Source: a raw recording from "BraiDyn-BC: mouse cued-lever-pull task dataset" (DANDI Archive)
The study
25 water-restricted, head-fixed mice were trained over 15 sessions to pull a lever with the right forelimb within 1 s of a tone and hold it for a water drop, while the dorsal cortex was imaged. The collection was made to relate cortex-wide activity to movement and to behavioural change during learning.

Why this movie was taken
It is one of many task recordings, not chosen for its content: training day 4, awake female VGluT1-Cre::Ai162 mouse, 159 days old. GCaMP6s in excitatory neurons reports population calcium, not single cells, through intact skull. Olfactory bulbs are at top, visual cortex at bottom, left hemisphere on the left. Left panel: blue-excited fluorescence, fixed contrast. Right panel: blue minus violet dF/F, reducing blood-flow signals (some remain on vessels), against each pixel's 25th percentile in this clip; black -5.4%, white +22.7%. The 59.4 s excerpt has 199 frames, each averaging 9 raw frames (about 0.3 s), so faster changes are blurred. No scale bar. Tones (0.2 s) at 3.9 and 39.1 s, both followed by successful pulls; water at 4.1 and 40.0 s. Longest pulling bouts, with licking: 4.0-11.0 and 39.9-46.7 s; shorter pulls occur between and after.

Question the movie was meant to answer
Does activity across the dorsal cortex change around tones, pulls, licking and water, and if so where and when?

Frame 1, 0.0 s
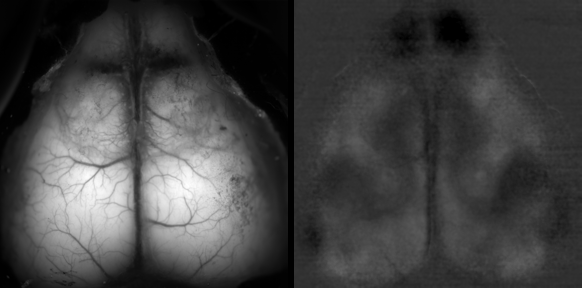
Excitatory (VGluT1) neurons across both hemispheres of the dorsal cortex carry GCaMP6s, whose fluorescence rises when spiking and synaptic input let calcium in. Each patch pools the cell bodies, dendrites and axons of many neurons, and the sensor's slow decay plus the 0.3 s averaging smooths out fast events. From front to back lie the olfactory bulbs, frontal motor areas, somatosensory cortex, and retrosplenial and visual cortex, with surface veins and the midline sinus absorbing light above them. In other work on trained mice, forelimb movement and licking engage motor and somatosensory cortex, often with widespread activation on both sides. Here a mouse on only its fourth training day will hear a tone, pull with the right forelimb and drink, so the test is where and when these populations respond.

Now, about 4 s before the first tone, the cortex is near its quiet level. Anterolateral frontal cortex and posterior visual and medial areas sit slightly above baseline, while lateral somatosensory cortex, probably including the whisker fields, and especially the olfactory bulbs sit below it. The pattern is roughly mirrored across the midline, as expected of spontaneous activity coordinated between hemispheres. The low bulb signal might reflect weak sniffing-related drive, though residual blood-flow signal could contribute.

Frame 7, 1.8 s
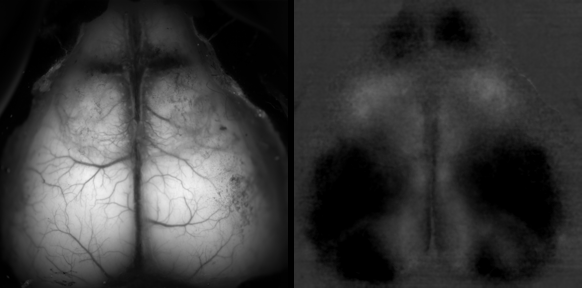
With no tone or water yet, the excitatory populations are moving through spontaneous network states, each lasting only a few hundred milliseconds. Paired parietal-somatosensory patches, perhaps the hindlimb or trunk fields, stand out at 0.3 s, then most of the cortex dips. By 0.9 s retrosplenial and adjacent medial cortex rise along both sides of the midline. Left visual cortex rises then too, most strongly around its rim, and the right joins at 1.2 s, so the hemispheres are not always in step.

Visual activity then collapses while the medial band outlasts it. By 1.8 s anterolateral frontal cortex rises on both sides as lateral somatosensory and much of visual cortex fall to at least 5% below baseline. This opposition probably reflects shifting thalamic and cortico-cortical drive, perhaps with less whisker input or active inhibition. Residual blood-flow signal might deepen the dips. The frontal rise could accompany unrecorded orofacial movement, but it precedes the tone by about 2 s, so the tone did not evoke it.

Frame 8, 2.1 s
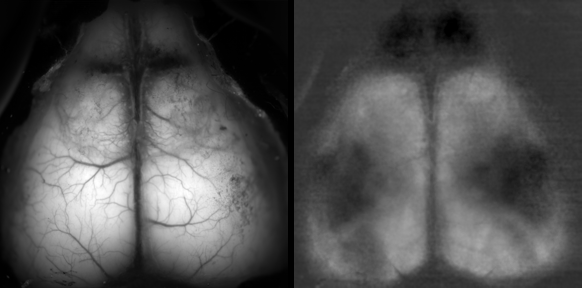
Excitatory populations across most of the dorsal cortex have switched on together within one 0.3 s step, turning the restricted frontal rise into a widespread, two-sided activation. Frontal motor, medial, retrosplenial and much of visual cortex climb to roughly 8-10% above baseline. Lateral somatosensory cortex rises from its deep trough too, but only to near or slightly below baseline, so the regional opposition persists on top of a shared increase. Left visual cortex lags at its centre while its rim and the right visual area are brighter, again showing imperfect symmetry.

Such speed fits synchronous spiking better than blood flow, which usually changes over seconds, and the still-low olfactory bulbs argue against a uniform lighting change. Shared thalamic and callosal drive, perhaps with a brief rise in arousal or preparation for a small face or tongue movement, probably recruits these areas; gross body movement is only about half the session average here. The tone is still 1.8 s away, so this large event sets a demanding baseline for any task response.

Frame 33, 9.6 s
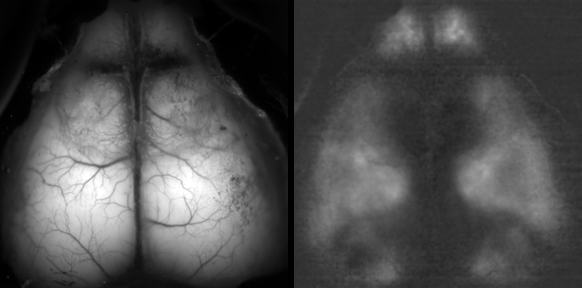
Once the mouse pulls and licks, its excitatory populations shift from brief, widespread states into a sustained, two-sided sensorimotor pattern. The earlier surge ends around a single recorded lick (2.4 s), and by 3.3 s a trough covers frontal and somatosensory cortex while right visual cortex is active. Lateral frontal and somatosensory areas begin to rise by 4.2 s, just after tone, pull and water (3.9-4.1 s), too close together to separate; bright midline vessels then are residual blood-flow signal, not neurons.

The left medial field, probably hindlimb, peaks near 20% at 7.2 s and eases to about 10% by 9.6 s. The probable forelimb strip is stronger on the right at 6.0 s (about 17 against 12%) and equal by 7.2 s, so there is no steady bias contralateral to the pulling limb. Passive movement of one forelimb activates contralateral forelimb and motor cortex in other mice (PMC10097678), so the two-sided pattern probably also reflects posture and licking; body movement is nearly twice the session average.

Visual cortex sits below baseline until 6.9 s, then switches on to roughly 10-15% by 7.5 s, with small medial and retrosplenial rises, and fades by about 9 s although pulling and licking continue. The bout therefore does not hold visual cortex down throughout. The olfactory bulbs climb in the same step and stay high, perhaps with sniffing.

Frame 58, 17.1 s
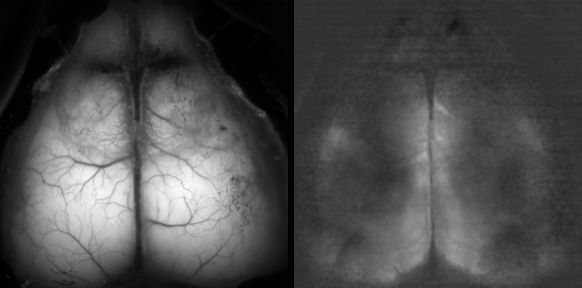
As the long pull-and-lick bout ends (11.0 s), excitatory populations leave the sustained sensorimotor pattern area by area, and short pulls then partly revive it. The medial somatosensory patches, probably hindlimb or trunk fields, are still strong at 10.8 s but fall to about 3% by 12.3 s, as visual cortex, especially on the left, and anterolateral sensorimotor cortex stand out. A brief pull at 12.5 s is followed by a quick, widespread rise that carries the medial fields to 8-9% and lateral, probably whisker, cortex to 11-12% by 12.9 s. After a pull and lick at 14.8 s the right forelimb region reaches about 14%. Lateral activity between these moments suggests continuing whisker, face or postural input.

The olfactory bulbs fade more gradually, reaching baseline or below by 15.9 s, perhaps as sniffing subsides, though blood flow could contribute. As somatosensory cortex quiets, visual cortex rises to roughly 11-17% at 16.5 s, then medial frontal and retrosplenial populations reach about 6-10% on both sides by 17.1 s. This spreads well beyond the residual vessel signal, so it is probably neural. It resembles the pre-tone medial state at 0.9 s, but a recorded pull and lick begin at 17.2 s, so it here leads into a movement rather than marking rest.

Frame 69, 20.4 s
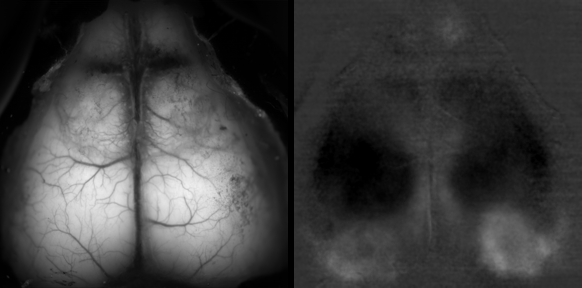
Between task trials, brief recorded lever pulls now punctuate the switching of excitatory populations. A pull with a lick (17.2-17.6 s) is accompanied by oblique bands on both sides at 17.7 s, running from probable hindlimb or trunk fields toward forelimb and orofacial cortex, at roughly 5-11% and stronger on the right. Limb and orofacial movement probably drives them. They largely collapse by 18.3 s; a medial frontal rise follows at 18.6 s, mixed with residual vessel signal. At 18.9 s, just after a second pull begins (18.7-19.2 s), most of the dorsal cortex rises within one 0.3 s step, most strongly at the left visual rim, which reaches about 15%. This fades to weak bands, and at 19.8 s only the paired medial somatosensory fields stand out there, so these fields can act separately from their neighbours.

By 20.4 s somatosensory cortex is in a deep trough while visual cortex, especially the right, is active, much as at 3.3 s. The left led at 18.9 s, so the hemispheres again differ in timing.

The olfactory bulbs brighten for about 2 s across both pulls, then fade. No water is delivered, so their rise does not require reward; sniffing with movement is plausible, with blood flow a possible contributor.

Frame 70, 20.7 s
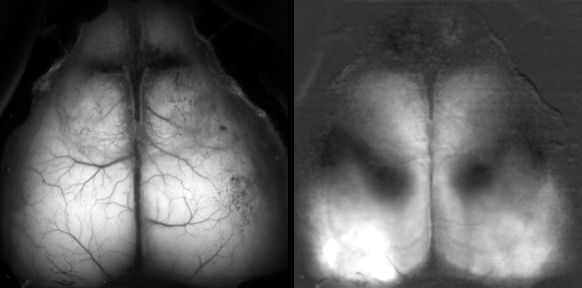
Excitatory populations across most of the dorsal cortex activate together within one 0.3 s step, repeating the trough-then-surge sequence of 1.8-2.1 s but more strongly and with visual cortex dominating. Left visual cortex exceeds the top of the display range (22.7%), overtaking the right, which led at 20.4 s and now reaches roughly 15%. Medial frontal and retrosplenial cortex rise to about 12-17% on both sides.

Somatosensory cortex joins unevenly: its posterolateral part climbs out of the trough, while the paired medial fields, probably hindlimb or trunk, and an oblique strip running anterolaterally from them recover only to about baseline. These are much the same territories that were active at 17.7 s, so they can be driven or spared as a group.

No pull, lick, tone or water is recorded within a second of this surge, and body movement is low, about half the session average. Such a surge therefore needs none of these. Shared thalamic and cortico-cortical drive, perhaps with a brief arousal change or an eye or face movement that was not measured, probably recruits these areas. The olfactory bulbs stay near baseline, arguing against a lighting change.

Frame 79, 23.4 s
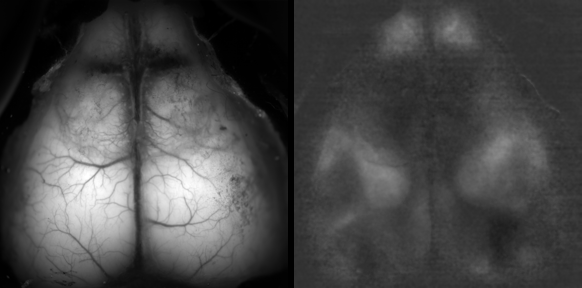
The excitatory populations end the surge area by area, then hand activity over to the somatosensory fields it spared. By 21.0 s left visual cortex falls to roughly half its peak, so visual firing probably stopped abruptly, while medial frontal and retrosplenial cortex decline only slightly. The frontal part collapses by 21.6 s as the somatosensory trough broadens. Left visual cortex rebounds to about 12% at 21.6 s, outlasting most of the right, and fades over the next second.

From 22.5 s lateral, probably orofacial or whisker, cortex rises, more clearly on the right, as the mouse licks briefly and pulls the lever (22.5-23.3 s). By 23.4 s activity fills an oblique strip and the paired medial fields on both sides, at roughly 5-9%, while medial frontal cortex is quiet. This reversal supports the earlier idea that these territories are recruited or spared together, and the timing makes limb and orofacial movement the likely driver. The olfactory bulbs climb from about 22.2 s, so sniffing with the movement is plausible. Midline vessels brighten at 22.5-22.8 s, a residual blood-flow or brain-motion signal that also appeared early in the first long pull. No tone or water occurs.

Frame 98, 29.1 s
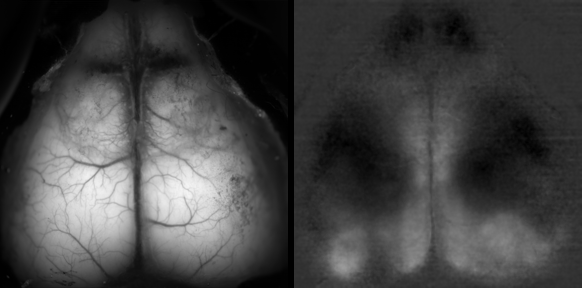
Excitatory populations now alternate between two opposed network states about every 2 s, entering the medial-visual one abruptly. The somatosensory strips and paired medial fields fade by 24.3 s. At 24.9 s most of the dorsal cortex rises within one 0.3 s step, led by right visual cortex at about 15%, then settles into weaker medial frontal, retrosplenial and visual activity until 26.4 s, while somatosensory cortex falls below baseline. The somatosensory pattern returns at 27.3 s during a recorded pull (26.6-27.5 s, with a lick), with right visual cortex low, and lingers mainly in the left medial patch at 28.2 s. Another one-step rise at 28.5 s, strongest in left visual cortex (about 13-16%), restores the medial-visual state, still present at 29.1 s.

Neither step coincides with a recorded pull or lick, whereas the somatosensory episode does. The olfactory bulbs are bright at 27.6 s and well below baseline at 26.4 and 29.1 s, favouring sniffing with movement, separated by quieter pauses, though blood flow could contribute. In awake, habituated rats, anterior cingulate and retrosplenial cortex form a default-mode-like network (PMC3220684); something similar may dominate those pauses. Visual cortex is less symmetric: the left is stronger at 26.4 s, but both sides are active at 29.1 s.

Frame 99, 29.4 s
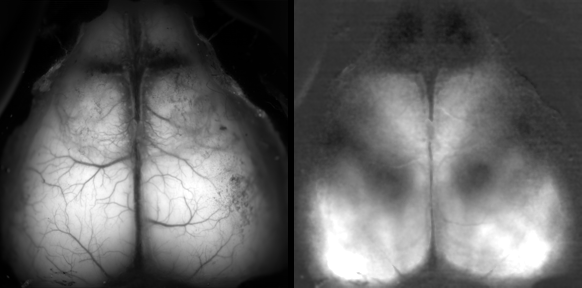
The excitatory populations fire another cortex-wide surge within one 0.3 s step, this time growing out of the medial-visual state already present at 29.1 s. Visual cortex leads: from a small left focus and a broader, weaker right patch, both sides now exceed 22.7%, with the rise reaching posterolateral cortex, probably including higher visual areas. Medial frontal cortex climbs to roughly 13-15% on both sides. Recruitment is more symmetric than at 20.7 s, when the left visual area dominated.

The paired medial somatosensory fields and the territory anterolateral to them climb out of their trough but reach only about 2-5%, so they are again largely spared. Shared thalamic and cortico-cortical input probably amplifies the existing state, perhaps with an arousal shift, an eye movement or preparation for a small movement. The olfactory bulbs remain below baseline, arguing against a lighting change, and the fine lines along vessels, perhaps slight brain motion, are too narrow to explain the broad rise. Without a tone or water, this surge exceeds the first pull's roughly 20% peak, so amplitude alone cannot identify task responses.

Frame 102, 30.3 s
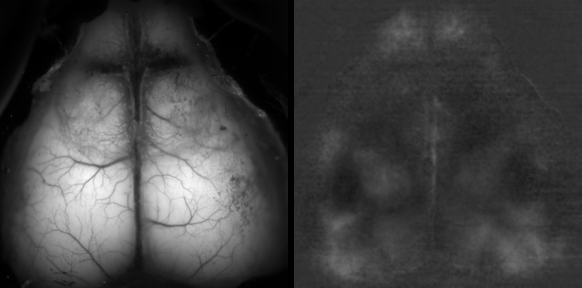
The excitatory populations end the surge within about 0.9 s, and nearly the whole dorsal cortex falls back together. Visual cortex drops sharply by 29.7 s and medial frontal cortex more gently, but both are down to roughly 3-5% by 30.0 s. So fast a fall, despite GCaMP6s's slow decay, suggests firing stopped abruptly, perhaps through recruited inhibition or loss of shared drive. By 30.3 s only the left visual rim and a right visual patch stay at roughly 5%.

A brief lever pull, without a lick, is recorded at 29.7 s, as the surge is fading, so preparing that movement may have contributed to it. The pull itself brings little somatosensory activity: the medial fields, probably hindlimb or trunk, are at about 4-5% at 29.7 s and only slightly above baseline by 30.3 s, while lateral, probably whisker, cortex sinks below it on both sides. The olfactory bulbs rise from below baseline at 29.4 s to about 4-5% by 30.0-30.3 s, so the animal may have resumed sniffing. The bulb-somatosensory coupling noted earlier is therefore looser than it seemed. The thin midline brightening is residual vessel signal.

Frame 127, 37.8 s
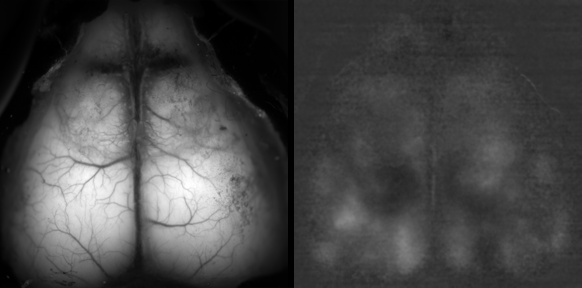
The excitatory populations resume alternating between somatosensory and medial-visual states, and the somatosensory ones again follow lever pulls. After a brief pull at 31.1 s the somatosensory strips reach about 4-8%, stronger on the left. During a longer pull (33.5-35.2 s, one lick) the probable forelimb fields reach about 12% on both sides by 34.8 s, and the right stays there at 35.4 s; the medial fields reach only 5-7%. The olfactory bulbs precede the first episode but peak after the second, so sniffing and somatosensory drive accompany each other without a fixed order.

Between these episodes left visual cortex jumps to roughly 20% at 32.4 s, with medial cortex, while the medial somatosensory fields lag. At 33.6 s, just after the pull begins, both visual areas reach about 20% or more and retrosplenial cortex 16-19% within one step, then halve by 33.9 s. The start of the movement might have triggered it, but similar surges occur without pulls. Visual cortex is still active with forelimb cortex at 34.5 s, so the two states can overlap. At 36.6 s medial frontal and retrosplenial populations are active while the centres of both visual areas and the bulbs dip, so the "medial-visual" state is not a fixed unit.

By 37.8 s only modest patches remain, a quieter, but not silent, starting point for the coming tone.

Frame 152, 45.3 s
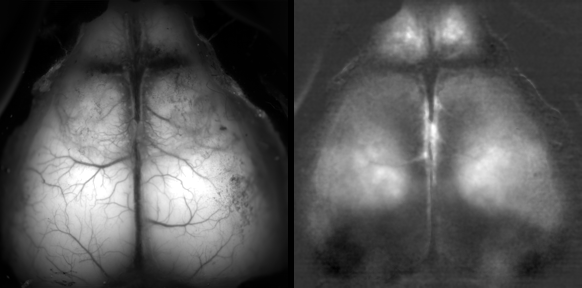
The second pull-and-lick bout brings back the sustained, two-sided sensorimotor pattern of the first, making a link to movement and drinking more convincing. Visual cortex had already risen to about 10% by 38.4 s, and at 39.0 s, around tone onset (39.1 s), excitatory populations are in the medial-visual state with the medial somatosensory fields suppressed. At 39.3 s it jumps, left visual cortex to about 17-22% and the right to 14%, then halves by 39.6 s. The tone may have amplified it, perhaps through small movements, as for sound-evoked visual-cortex activity in other mice (PMC9905016), but such steps also occur without tones and none followed the first tone. Small posterolateral patches, probably auditory cortex, appear by 39.6 s, reaching about 10% on the right and 5% on the left before water (40.0 s). They are the best candidate for a tone response, but were only 2-4% after the first.

Paired somatosensory fields rise by 40.5 s and reach roughly 17-20% by 44.4 s, except the left forelimb strip (about 10%), then spread laterally. Body movement is then the highest of the clip. The right strip exceeds the left by several percent, so again there is no contralateral bias. Lateral visual cortex stays below baseline. The olfactory bulbs climb later, to about 15% by 45.3 s, perhaps with sniffing. Bright midline lines are residual vessel signal.

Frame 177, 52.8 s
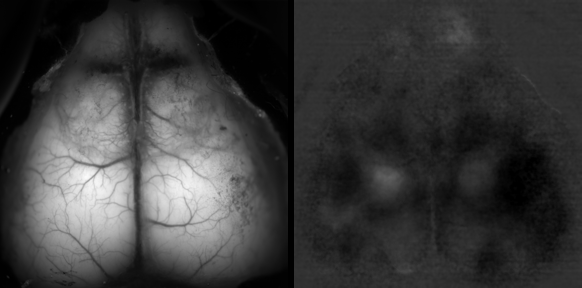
As the second long bout ends (46.7 s), excitatory populations leave the sensorimotor pattern in much the order seen after the first. Somatosensory activity eases at 46.5 s and is only about 5% by 47.7 s, probably because limb and orofacial drive has dropped. Visual cortex rises meanwhile, the right more strongly at first, and both sides reach roughly 10% or more by 49.2 s with lateral, probably whisker, cortex. Short pulls with licking fall inside this phase (48.2-48.7 and 49.9-50.4 s): the first brings somatosensory cortex back to about 7%, the second barely does. Visual cortex can therefore recover without pulling and licking stopping altogether; body movement has fallen to about 0.6 of the session average, so its vigour may matter more.

At 51.6-51.9 s visual, retrosplenial and medial frontal populations climb together to roughly 15-18, 14 and 10%, just before another pull (52.1-52.4 s), while the medial somatosensory fields and anterolateral cortex stay quiet. Lateral patches stay active here, so whisker cortex can side with the medial-visual state. By 52.8 s nearly all areas collapse, lateral cortex deepest, sparing the paired medial fields, especially the left.

The olfactory bulbs fade over seconds, the left well before the right, perhaps from unequal nasal airflow or residual blood-flow signal.

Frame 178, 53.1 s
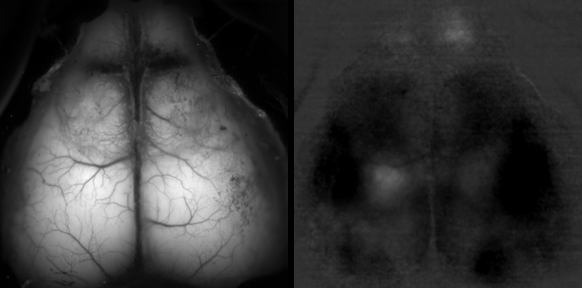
Excitatory populations in lateral somatosensory cortex, probably including the whisker fields, fall further on both sides. Their darkest parts are now at least 5% below baseline, and frontal sensorimotor cortex dips more weakly. The paired medial fields, probably hindlimb or trunk, now separate: the left holds at about 5%, while the right fades toward baseline. One-sided input from the right hindlimb or trunk could sustain the left field, but so could spontaneous activity or the slow decay of GCaMP6s. Its sharp contrast with the neighbouring trough shows that somatosensory fields need not switch together.

The lateral drop is probably lost thalamic drive or local inhibition, with residual blood-flow signal perhaps deepening it. The centre of right visual cortex also dips, while posteromedial cortex stays near baseline.

The right olfactory bulb brightens to about 5% with little change in the left, again consistent with unequal nasal airflow. Sniffing and whisking are often coupled in mice, yet probable whisker cortex falls as this bulb rises. No tone or water occurs.

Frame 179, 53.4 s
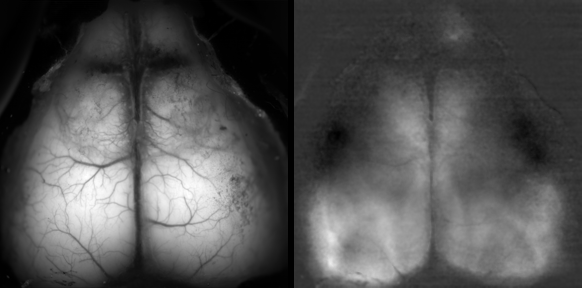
Excitatory populations fire another cortex-wide surge within one 0.3 s step, again out of a deep lateral trough and without a tone or water. Posterior cortex dominates: the left visual rim, probably higher visual areas, reaches about 16-19%, while the centre of left visual cortex lags. Right visual cortex, dipping a moment ago, climbs to roughly 10%, as do medial frontal and retrosplenial cortex on both sides.

The left medial somatosensory field rises only slightly, to about 7%, and the right to about 4%, so the surroundings overtake the left field and its one-sided prominence disappears. The surge again recruits this territory less than its neighbours. Lateral somatosensory cortex recovers from behind, leaving anterolateral foci, perhaps whisker or face fields, below baseline on both sides.

This repeat suggests that shared thalamic and cortico-cortical drive recruits a preferred medial-visual network, possibly as inhibition is released or arousal shifts. A lever pull is recorded from 53.4 s, in this same frame, so starting a movement could have triggered it, although the 20.7 s surge came with no recorded pull or lick. The right olfactory bulb barely changes, arguing against a lighting artefact.

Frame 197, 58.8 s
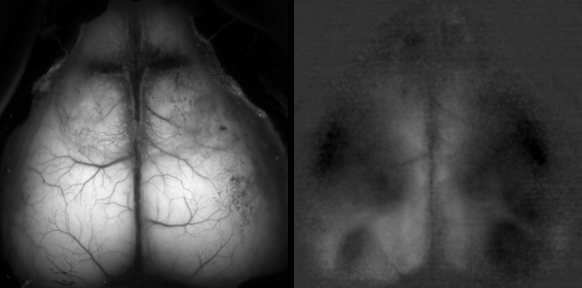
The excitatory populations end the surge within about 0.9 s, then return to switching between weak somatosensory and medial-visual states, although the mouse keeps pulling until 57.3 s. By 54.3 s the paired medial somatosensory fields stand out modestly, at about 3%, while bright midline vessels mark residual blood flow or brain motion. Somatosensory cortex averages only 1-2% through this pull bout. Here licks are few and body movement is near the session average, whereas the earlier long bouts combined continuous licking with vigorous movement. Sustained somatosensory activity therefore follows licking, posture and vigour more than lever pulling itself.

Right visual cortex drops to about 5% below baseline at 55.2 s with the left near baseline, probably reflecting unequal visual drive or local inhibition. At 56.7 s, in mid-bout, another widespread surge rises within one step, left visual cortex to nearly 20% and medial frontal and retrosplenial cortex to 10-13%, and decays by 57.0 s. The medial-visual state lapses at 57.9 s and reappears at 58.8 s.

Both olfactory bulbs stay active through much of this alternation, the right more strongly, and fall by 58.8 s, so they are not tied to the somatosensory state. At 58.8 s the visual centres dip while medial cortex reaches about 4-7%, as at 36.6 s, so this partial uncoupling recurs. Anterolateral, probably orofacial, cortex is again in a trough.

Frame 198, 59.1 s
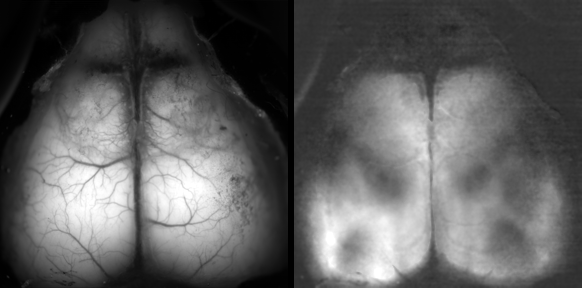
Excitatory populations fire another cortex-wide surge within one 0.3 s step, again amplifying a medial-visual state already in place and with no tone or water. The last recorded pull and lick ended almost 2 s earlier and body movement is low. The left visual rim, probably higher visual areas, nears or reaches 22.7%, while right posterior, medial frontal and retrosplenial cortex reach roughly 10-18%.

The centres of both visual areas, which dipped at 58.8 s, rise but remain islands of weaker activity, the right lower than the left. As at 53.4 s, this rim-first recruitment suggests cortico-cortical or higher-order thalamic drive rather than a simple visual input to primary visual cortex, although local inhibition could also hold the centres back.

The paired medial somatosensory fields reach only about 5%, and left anterolateral cortex stays near baseline, so these territories are again relatively spared. The olfactory bulbs remain near baseline, arguing against a lighting change. Fine lines along vessels hint at slight brain motion, so a small face or postural movement remains possible.

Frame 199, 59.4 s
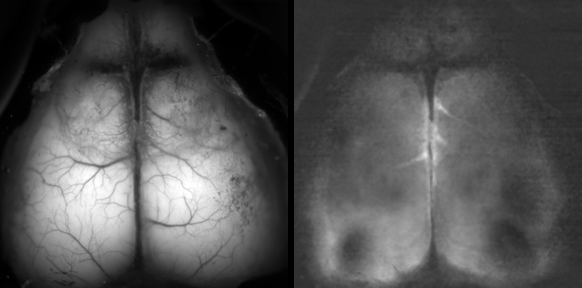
The excitatory populations end the fifth-second-old resting state's surge almost as fast as they began it, with much of the medial and visual cortex losing roughly a third to a half of its signal in 0.3 s. The left visual rim falls from near 22.7% to about 10-13%, and medial frontal cortex from about 13-16% to 7-8%. Given GCaMP6s's slow decay, firing probably stopped abruptly, perhaps through recruited inhibition or loss of shared drive. Posteromedial and visual-rim populations hold longest, while the centres of both visual areas sink close to baseline, so they remain uncoupled from their surroundings.

The medial somatosensory fields change least and now nearly match their neighbours, because the surrounding activity has dropped to their level. The olfactory bulbs rise slightly as the cortex falls, as after the 29.4 s surge; resumed sniffing is possible. Bright branches along the midline are residual vessel signal or brain motion.

The clip ends with this surge, tied to neither tone nor water and to no recorded pull or lick, whereas sustained two-sided somatosensory activity accompanied both long bouts of pulling with continuous licking.

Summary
Excitatory neurons of the dorsal cortex, linked by thalamic, cortico-cortical and callosal inputs, raise their calcium when driven together, and GCaMP6s reports this as pooled activity. The cortex was never silent. Between the long bouts it mostly alternated, over a second or two, between a somatosensory state and an opposed medial-visual state (medial frontal, retrosplenial and visual cortex). From 16 to 38 s the somatosensory state mostly came during or just after short recorded pulls (17.7, 23.4, 27.3, 31.5, 34.8 s). About ten widespread surges rose sharply within one 0.3 s step (2.1, 18.9, 20.7, 24.9, 28.5, 29.4, 33.6, 53.4, 56.7 and 59.1 s), mostly led by visual or medial cortex, with the medial somatosensory fields, probably hindlimb or trunk, recruited less.

During both long bouts of pulling with continuous licking, switching gave way to sustained, two-sided activity in limb and probable orofacial cortex, peaking near 20% around 7.2 and 44.4 s, probably driven by motor commands and touch. Visual cortex was low for much of these bouts but rose within the first (7.5 s) and as each declined. A later pull bout (53.4-57.3 s) with few licks brought little somatosensory activity. The olfactory bulbs fluctuated partly independently, perhaps with sniffing.

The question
Yes for movement with licking, only tentatively for the tone, and no for water. Somatosensory cortex on both sides is elevated through much of 4.5-10.8 s and 40.5-46.5 s, and follows body movement from one 2 s period to the next. Between 16.5 and 38 s it averages about 4% during and just after short pulls and about baseline otherwise. Two other sessions from this mouse show the same direction of difference. Neither hemisphere shows a steady bias contralateral to the pulling limb; in the second bout the right forelimb strip is the stronger. Licking, posture and pulling cannot be fully separated, but the weak response in the late pull bout argues against lever pulling alone. Posterolateral patches, probably auditory cortex, at 39.6-40.5 s are the best candidate tone response, but were weak at the first tone. Visual cortex also jumps at 39.3 s, just after the second tone, from a state already building. Tone, pull and water fall within about a second and only two trials occur. Surges away from task events (20.7, 29.4 s) match or exceed the first bout's peak, so amplitude alone identifies nothing.

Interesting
1. Surges repeatedly favour medial-visual cortex over medial somatosensory fields. Some begin with or just before a pull (29.4, 33.6, 53.4 s), others come with no recorded pull or lick (20.7, 59.1 s), and overall their timing relative to pulls is not clearly beyond chance here. Arousal shifts or small unmeasured movements could recruit a preferred network. The pattern is fairly certain, its cause is not. Align many surges with pupil, face video and lever traces, then silence candidate thalamic inputs.

2. The centres of both visual areas can stay low while their rims and medial cortex are active (58.8-59.4 s). Local inhibition, or drive reaching higher visual areas first, might explain this. I am moderately sure of the uncoupling, less sure of the area borders. Map them retinotopically, track the eyes, and image inhibitory neurons.

3. One medial somatosensory field or olfactory bulb can be active with little in its partner (left field and right bulb, 53.1 s). One-sided limb or trunk input and unequal nasal airflow are possible. The asymmetry is clear here, but its meaning is a guess and blood flow could contribute to the bulbs. Film the hindlimbs, measure airflow in each nostril, and image a calcium-independent control mouse.

